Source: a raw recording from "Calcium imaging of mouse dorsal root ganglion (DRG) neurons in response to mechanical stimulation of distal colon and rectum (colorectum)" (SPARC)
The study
The authors keep mouse DRGs connected to the colorectum ex vivo, stimulate the colorectum mechanically (distension, mucosal shear) and then chemically, and image the ganglia to find which neurons respond and where they lie.

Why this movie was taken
It is one of many routine recordings across ganglia, animals and stimuli, not chosen for what it shows. It is an L1 DRG of mouse 20200618 (male, 25.8 weeks, saline group). The stimulus, read from the file name, is fluid flow along the colorectal lining (mucosal shear); onset times are not recorded. VGLUT2 sensory neurons express GCaMP6f (brighter when calcium rises); widefield. Few neurons of a ganglion serve the colon. Top: fluorescence as deposited, reduced in size. Bottom: same field, aligned, each spot's rise over baseline relative to its surroundings (black none, white 4%), lightly smoothed; whole-field changes are hidden, and movement, focus shifts or debris can light it up. Rings or crescents are probably dust. 175 frames, 0 to 34.8 s, one kept in 12, so brief events can be missed. Scale not recorded; the record's pixel size and frame rate don't fit this file.

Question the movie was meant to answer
Do any neurons in this ganglion change their calcium signal during mucosal shear, and if so, which and when?

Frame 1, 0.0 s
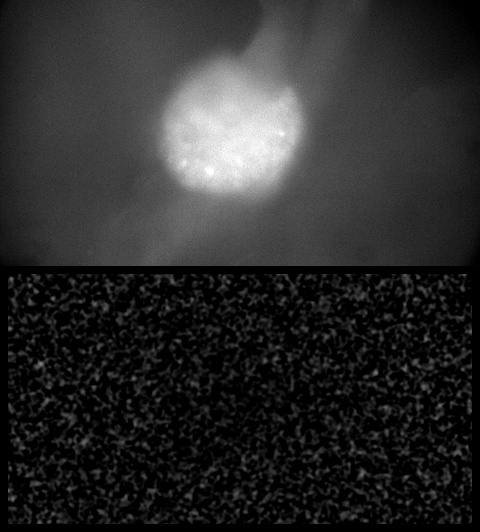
This L1 dorsal root ganglion is a compact, rounded mass of sensory neuron cell bodies, with paler nerve or root tissue leaving it at opposite ends. Each neuron sends one axon branch to the periphery and another toward the spinal cord. The few that serve the colorectum probably reach it through the lumbar splanchnic nerves. In other work, fluid shear deforms endings in or near the mucosa and opens mechanosensitive channels. The resulting spikes travel up the axon and can invade the soma, where voltage-gated channels admit calcium. GCaMP6f in the VGLUT2 neurons should then brighten within a fraction of a second and fade more slowly, so the experiment asks which somata receive colorectal traffic.

For now the ganglion shows no localized response. Its neurons share a strong resting glow, blurred together by light from cells at other depths. A few compact spots, probably somata, stand out near the margins, the brightest close to the end with the fainter nerve. Their brightness could reflect more indicator, higher resting calcium or poor health, and does not by itself mean firing. The change map holds only fine grain, no stronger over the ganglion than outside it, so no cell stands above baseline.

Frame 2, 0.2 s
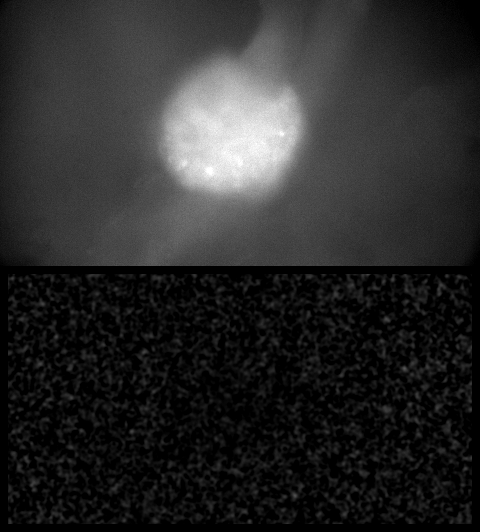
The ganglion's neurons stay at their resting calcium level over this fifth of a second. No soma rises above its surroundings, and the compact spots near the margins keep their place and brightness. For the dimmer ones this steadiness fits a standing difference in indicator content or resting calcium better than a burst of spikes just arriving. The brightest one sits at the top of the brightness scale, where a further calcium rise could not show, so its steadiness says nothing about its firing. The change map's grain is fainter than before, but it fades outside the ganglion as well, where there are no labelled somata, so this is noise rather than neurons falling quiet.

The silence says little about shear sensitivity yet. The flow may not have begun, this ganglion may hold few colonic neurons, or a lone spike may admit too little calcium to show through the out-of-focus glow of neighbouring cells.

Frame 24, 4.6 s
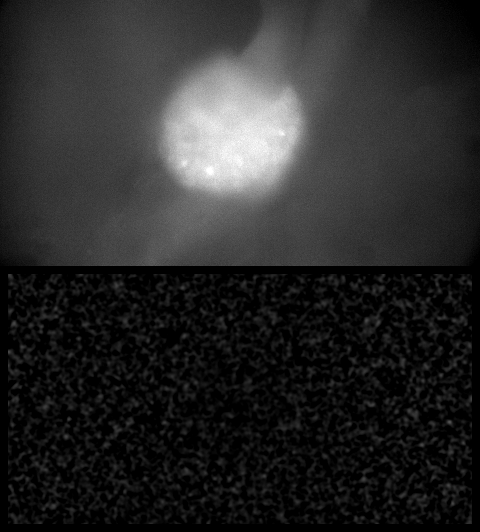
The ganglion's neurons stay close to rest through 4.4 s, and the flow then probably begins. At 4.6 s the whole field dims within one frame, by about 1% over the ganglion and 3% in the unlabelled surroundings. A calcium fall would be strongest where the labelled somata are, so this is a change in stray light rather than neurons falling quiet. In distension recordings of this ganglion the same kind of dimming opens spells of about 5 s, the length of the pressure steps used by this group (PMC6513768). It therefore probably marks the stimulus switching on, and makes the first 4.4 s a pre-flow baseline.

That baseline holds no strong response. Two faint rises of about 0.4%, at one inner site near 1 to 2.4 s and at another near the centre around 3 s, are too close to noise to count as firing. Strong, prolonged firing in well-focused neurons is unlikely, while isolated spikes or activity in deep, blurred cells could be missed. The dimmer marginal somata keep their standing glow.

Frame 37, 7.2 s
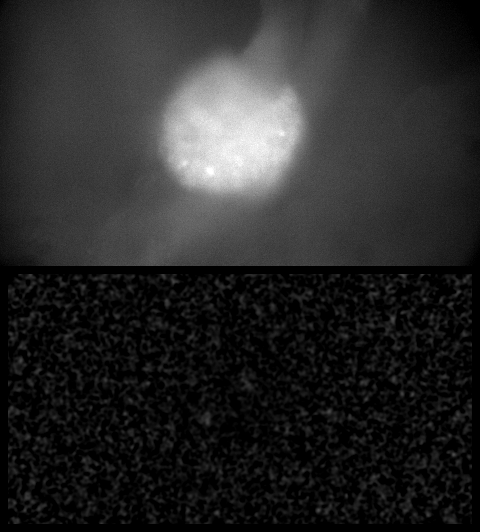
One neuron has probably fired a brief burst, the first clear candidate response in this ganglion. It lies a short way inward from the brightest soma. Its calcium signal climbs out of the noise between 5.6 and 6.2 s, peaks at 6.4 to 6.6 s and is lower but still raised at 7.0 to 7.2 s. A quick rise and slower fall fit spikes letting calcium into a soma through voltage-gated channels, then pumps and buffers clearing it while GCaMP6f unbinds. The rise is about 1% in the fluorescence itself once averaged over the soma, too small to see by eye and probably diluted by out-of-focus light from neighbours. The ganglion as a whole does not move detectably, which argues against drift as the cause.

The rise starts 1 to 1.5 s after the probable flow onset. That timing would suit a colonic ending reached by the flow, but one event cannot separate an evoked from a spontaneous burst. A fainter patch near the ganglion's centre at 7.2 s could be a second neuron starting.

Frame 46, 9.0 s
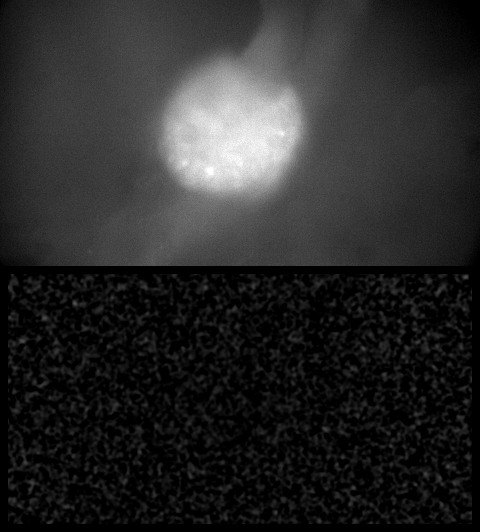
The candidate neuron just inward from the brightest soma keeps firing and then winds down, and a second neuron near the centre has probably joined it briefly. The candidate recovers slightly from its dip at 7.0 s and holds a raised signal from 7.4 to about 8.0 s, falls to roughly half by 8.4 s and is only faintly above baseline by 9.0 s. The dip is small, so this may be two groups of spikes or one uneven train, in which calcium is topped up before the earlier load has cleared. The decline then fits extrusion and buffering once spikes slowed.

The central patch sharpens to a compact spot at 7.4 s, with a rise of about 0.9%, and fades by about 8 s. Its brevity fits a few spikes in one soma, though it is weaker and less certain than the first cell. Both neurons lie well apart, and both are active within four seconds of the probable flow onset. Sparse colonic afferents responding to flow would look like this, but so would spontaneous firing or input from another tissue.

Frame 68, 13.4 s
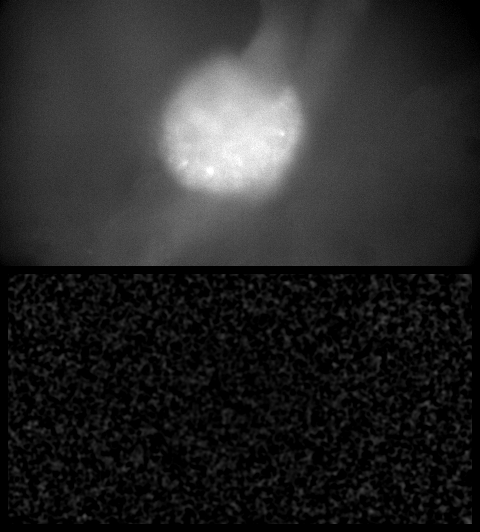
The ganglion keeps up a low level of activity in these 4.4 s, with no strong discharge. The candidate neuron just inward from the brightest soma is at most faintly above baseline until about 11 s and does not burst again. The central neuron stays weakly raised, by about 0.6%, through most of the interval, with small crests near 10.4 and 12 s. That could be a few scattered spikes whose calcium is cleared before it builds up. A spot beside the candidate at 9.4 to 9.6 s is too brief to count.

A third site rises faintly from about 11.5 s. It lies inward too, about a quarter of the ganglion's width from each of the other two neurons, and is still close to noise. If flow is running, as the stray-light change at 4.6 s suggests, the candidate's ending may have adapted to steady shear or responded only to its onset. An isolated spontaneous episode would fit equally well. The dimmer marginal somata keep their standing glow.

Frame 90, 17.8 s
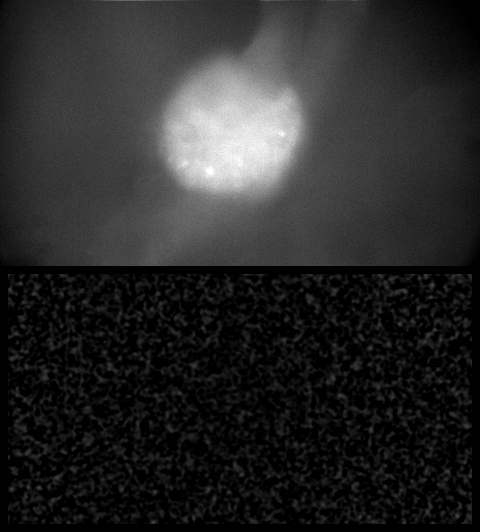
One inner neuron, the third site, probably keeps firing weakly, while the two earlier candidates are quiet. Its signal stays about 0.4% above its surroundings on average through these 4.4 s, with small crests near 15, 16 and 17 to 18 s that single frames barely show above the grain. A low, uneven signal lasting seconds would fit sparse spikes that arrive before calcium has fully cleared, rather than one burst. A slow local focus change is possible, although no other place in the ganglion shows a comparable rise.

The candidate just inward from the brightest soma has settled to baseline, and the central neuron has fallen back too. With flow probably still on, this is not the picture of a strong, maintained shear response in well-focused cells. A rapidly adapting ending and an isolated spontaneous discharge remain equally possible for the first candidate. The third neuron could be a weakly driven afferent or simply one with ongoing activity.

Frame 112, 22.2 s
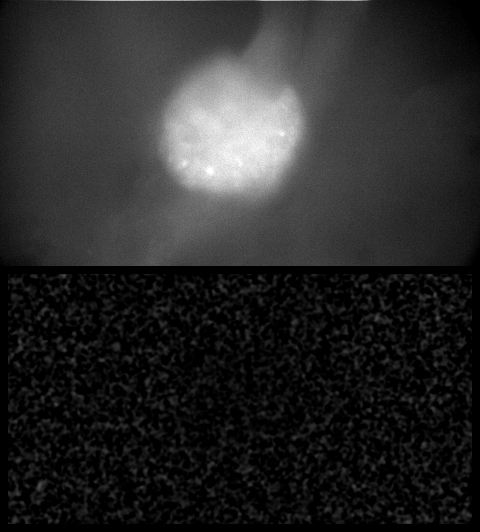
The third neuron gives its clearest signal here, then falls quiet. Already weakly raised, it brightens to a compact spot at 19.0 to 19.6 s, strongest at 19.2 to 19.4 s, and is back near baseline by about 21 s. The cell is not the first candidate. It lies about a quarter of the ganglion's width away, inward and toward the centre. A short group of spikes on top of sparse ongoing firing would give this shape, with calcium cleared within a second or two. The rise is only about 0.5 to 0.7%, so a spike count cannot be read from it.

The first candidate and the central neuron stay quiet through 22.2 s. Flow is probably still on, so this neuron's activity falls within the stimulus but starts and ends without any visible change in it. That fits a weakly driven ending no better than it fits spontaneous firing. No well-focused neuron shows strong, lasting activity.

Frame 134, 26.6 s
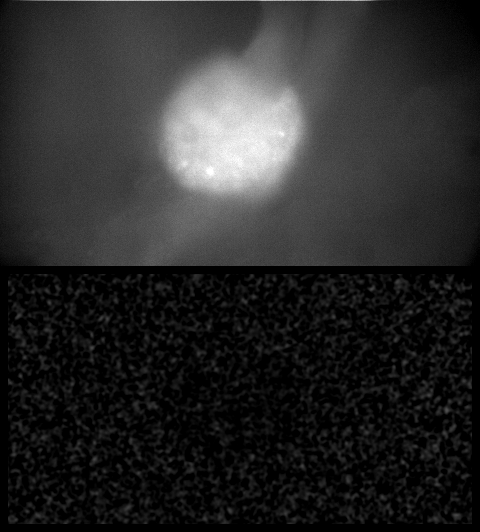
The neurons are quiet in these 4.4 s, and at the end of them the flow probably stops. No soma rises above its surroundings, and the third neuron's signal has gone. At 26.4 s the whole field brightens, again more strongly in relative terms outside the ganglion than over it, reversing the dimming at 4.6 s. This is a change in stray light, not calcium entering every neuron. In distension recordings of this ganglion the same kind of brightening follows each spell of stimulation. The flow therefore probably ran for about 22 s, from 4.6 to 26.4 s.

On that timing the last five seconds of shear drew no visible activity from any well-focused neuron. The first candidate has been silent for most of the stimulus, so a maintained shear response there is unlikely. A brief response to onset followed by adaptation, or a spontaneous burst, would both still fit. Flicker in the unlabelled tissue outside the ganglion, including a small cluster at 25.8 s, is noise. Weak firing in deeper cells could be hidden by blur.

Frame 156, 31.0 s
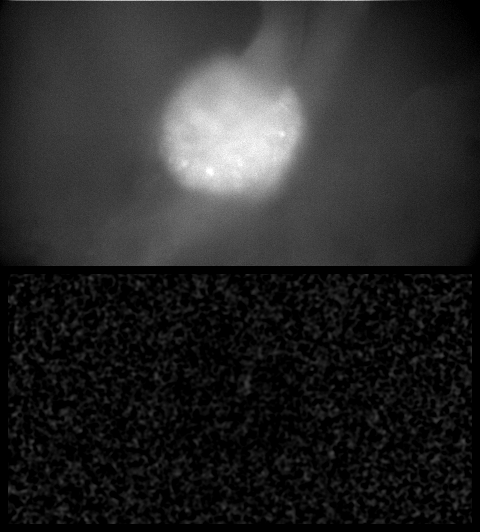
The central neuron probably fires again, and this is its strongest episode so far. Its signal climbs slowly out of the grain from about 28.8 s, is distinct by 29.8 to 30.0 s, stays high at 30.2 to 30.8 s and is weaker at 31.0 s. The rise reaches about 1%. A climb over more than a second is slower than a single spike would give and fits a train of spikes, each adding calcium before the last load has cleared. It sits at the same place as the spot at 7.4 s, so this is probably one cell active repeatedly rather than a new responder.

The first candidate stays quiet. The third neuron shows only a faint rise near 28.0 to 28.6 s. The episode begins about two and a half seconds after the probable end of flow, so it is not a response to ongoing shear. An ending recovering its shape as flow stops, or the colorectum contracting, could drive it, but spontaneous firing is at least as likely. Tissue movement over this time is too small to explain it.

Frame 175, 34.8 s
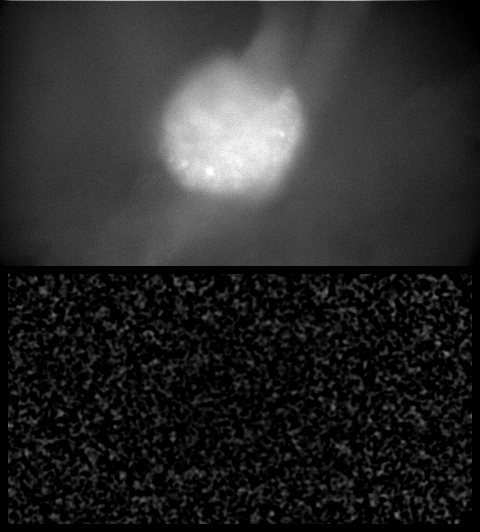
The central neuron probably fires weakly twice more before the recording ends. Its signal dips close to the grain at 31.2 to 31.6 s, then returns at the same place at about 32.0 to 32.2 s and again at 32.8 to 33.4 s, each weaker than the episode at 30 s. Repetition at one fixed site makes chance flicker unlikely, and short rises separated by partial falls fit small groups of spikes with calcium cleared between them. The first candidate and the third neuron stay quiet. The stronger grain at 34.8 s spans the whole field, as it did in the first frame, so it is noise rather than the neurons becoming active.

Over the whole recording, the first candidate fired once, from about 6 to 8.5 s. The central neuron was active near 7.4 s, weakly between about 9 and 13 s and again from about 29 to 33 s. The third was weakly raised from about 11.5 to 21 s. If flow ran from 4.6 to 26.4 s, only the first candidate's burst lies close to its start. No neuron held a strong response through the flow, which fits sparse colonic innervation, rapid adaptation or simply spontaneous activity.

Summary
The ganglion houses sensory neuron cell bodies whose peripheral axons reach many tissues; only a few are expected to serve the colorectum. In other work, spikes set off by shear at the endings reach the soma and admit calcium, which brightens GCaMP6f. Here the VGLUT2 neurons kept a strong, blurred resting glow. The whole field dimmed at 4.6 s and brightened at 26.4 s, a stray-light change that probably marks flow on and off. One neuron just inward from the brightest soma probably fired from about 6.0 s, peaked at 6.4–6.6 s, stayed raised to about 8.0 s and faded by 9.0 s. A central neuron fired briefly near 7.4 s, was weakly raised from about 9 to 13 s, and fired more strongly at 30.2–30.8 s, with weak repeats near 32 and 33 s. A third inner neuron was weakly raised from about 11.5 to 21 s, most clearly at 19.2–19.4 s. All rises were about 1% or less.

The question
The movie answers this partly. Two neurons probably changed their calcium during the likely flow period soon after its start: the first candidate (6.0–8.4 s) and, more weakly, the central one (7.2–7.6 s). A third was weakly active from about 11.5 to 21 s. The central neuron's largest rise, near 30 s, came after flow had probably stopped. None of this shows a shear response. In other recordings of this ganglion the same first and central sites also light up at other times: the first near 2 s, before the first distension step in one, and after 29 s, when the last step had probably ended, in another. Colorectal mucosal afferents are usually silent at rest and insensitive to distension (PMC6288476), so ongoing or mixed activity is the safer reading. The rises also fall short of the 3% within 200 ms that the group has used to score a transient (PMC6513768). No well-focused neuron held strong firing through the flow. Weak, deep or very brief responses, and any rise shared by the whole ganglion, could be missed.

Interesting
1. The first candidate's burst began 1 to 1.5 s after the probable flow onset and did not recur. It could be a rapidly adapting afferent or a spontaneously active cell. Confidence in the burst is good, in its cause low. Repeated, time-stamped flow steps, the full frame series and colonic retrograde tracing would help decide.

2. The central neuron was active while the first candidate fired, and the two sites overlap again near 30–31 s in a distension recording. Shared input or coupling through satellite glia is a guess. Such coupling was absent in 3-month mice but present from 8 months (PMC9916822), and this animal is about 6 months old. Chance overlap of two active cells is at least as likely. Correlating full-rate traces across trials, then applying a gap-junction blocker, would test it.

3. The bright marginal somata showed no firing, but the brightest sits at the top of the brightness scale, so a calcium rise there could not be seen. The dimmer ones may hold more indicator or higher resting calcium, or be unhealthy. A shorter exposure, ratiometric calcium imaging, a viability dye and a depolarizing potassium challenge would separate these.

